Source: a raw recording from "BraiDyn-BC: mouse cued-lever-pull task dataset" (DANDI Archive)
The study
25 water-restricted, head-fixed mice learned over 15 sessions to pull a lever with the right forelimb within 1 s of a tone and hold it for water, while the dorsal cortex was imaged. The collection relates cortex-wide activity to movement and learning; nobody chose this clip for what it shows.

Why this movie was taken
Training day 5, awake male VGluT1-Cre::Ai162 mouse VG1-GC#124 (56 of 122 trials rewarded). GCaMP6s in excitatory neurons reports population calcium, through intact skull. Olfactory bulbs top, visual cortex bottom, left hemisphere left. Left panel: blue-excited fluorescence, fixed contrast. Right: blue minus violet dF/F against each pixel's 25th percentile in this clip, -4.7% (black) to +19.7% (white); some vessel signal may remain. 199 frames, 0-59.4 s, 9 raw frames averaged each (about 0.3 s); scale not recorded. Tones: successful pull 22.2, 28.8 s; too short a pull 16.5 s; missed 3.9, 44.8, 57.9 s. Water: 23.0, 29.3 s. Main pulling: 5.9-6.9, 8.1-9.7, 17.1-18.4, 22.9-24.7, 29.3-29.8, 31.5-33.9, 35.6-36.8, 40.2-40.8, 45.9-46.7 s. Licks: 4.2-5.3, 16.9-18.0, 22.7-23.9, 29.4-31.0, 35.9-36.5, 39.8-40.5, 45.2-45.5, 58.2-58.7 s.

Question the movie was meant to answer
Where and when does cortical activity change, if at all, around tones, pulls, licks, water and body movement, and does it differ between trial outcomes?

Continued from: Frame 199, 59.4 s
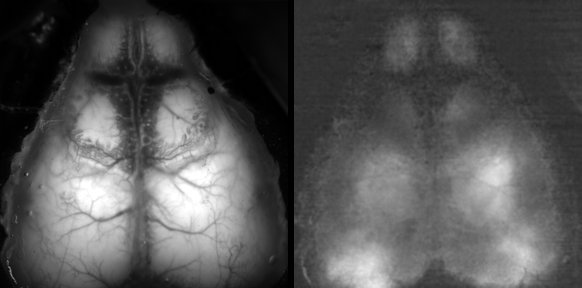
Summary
Excitatory neurons across the dorsal cortex moved between shared, mostly bilateral states, with GCaMP6s reporting their pooled, slowed activity. Away from the main bouts, posterior and retrosplenial cortex became active with brief lever movements (0.3-1.8, 10.5-13.2 and 54.0 s), or lateral frontal and far-lateral cortex did in a quiet mouse (14.4-15.0, 21.9, 48.9-51.9 and 57.6 s).

Around licking and pulling, excitation spread through both hemispheres. The sinus and its veins brightened at all nine logged lick onsets (such as 4.2, 8.7, 22.5, 29.4, 39.9 and 58.2 s), but weakly or not at all when pulling started without licking (6.0, 31.5, 54.0 s). Blood leaving the draining veins fits, as at running onset in other mice [PMC11931294]. Once this cleared, frontal cortex usually faded first. Somatosensory activity lasted longer, often right-led, probably carrying bodily feedback (18.6, 24.6, 46.5 and 59.4 s), and visual cortex sometimes joined. Deep lows often followed, perhaps from reduced firing plus blood inflow.

The olfactory bulbs kept partly separate time, probably with sniffing. They were at their floor in several quiet periods (14.4, 29.1, 53.4 and 57.6 s) and rose during or after licking (18.0, 30.6, 41.1, 46.5 and 59.4 s).

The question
Partly answered. Activity changed most clearly with movement: across two-second bins, lateral somatosensory signal rose and fell with body movement (rank correlation about 0.8). Both hemispheres were engaged at onset, then mainly somatosensory and visual areas (45.9, 59.4 s). No tone response could be isolated: far-lateral patches were already climbing before the tones at 16.5, 22.2 and 28.8 s, and the one local step at a tone (57.9 s, right posterior-lateral) did not recur at the others. A left-led frontal patch at 29.1 s also began before its tone, so forelimb preparation is unproven. Water added no distinct pattern. Successful, too-short, missed and uncued bouts looked broadly alike, and visual state differed between the two successes. With six tones, overlapping events, residual blood signal and 0.3 s averaging, an outcome difference cannot be excluded. Changes outside the task were comparably large (11.7, 54.3 s).

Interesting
1. The bulbs often switched on as cortex quieted (41.1-42.0, 46.5-47.7 s), and after all eight lick bouts that could be followed they were higher than during licking, as in another mouse of the dataset (13 of 13). In awake mice, mitral and tufted activity follows sniffing [PMC3610170], which may resume after licking. The separation is fairly secure, the cause is not: the bulbs were already raised during licking at 23.7 s and reached only about 5% at 37.5 s. Record nasal airflow, and block the nostrils.

2. The right lateral somatosensory focus led in every main pull, although the right forelimb pulled, and could begin before the lever moved (44.7-45.0, 58.8 s). Left whisker, face or postural input could explain it. Most bouts in another mouse, and this mouse on other days, also lean right, so a shared posture or uneven optics is a serious alternative. Map whisker, limb and trunk areas, track both body sides, and swap the lever paw.

3. Lateral frontal and posterior states alternated with little body movement and no licking (48.9-57.6 s). In other mice, anterior lateral frontal cortex fluctuates most at rest [PMC10592480], so this could reflect quiet rest versus arousal. Confidence is moderate. Compare pupil, whisker and jaw video over the session, with a GFP control for blood signal.

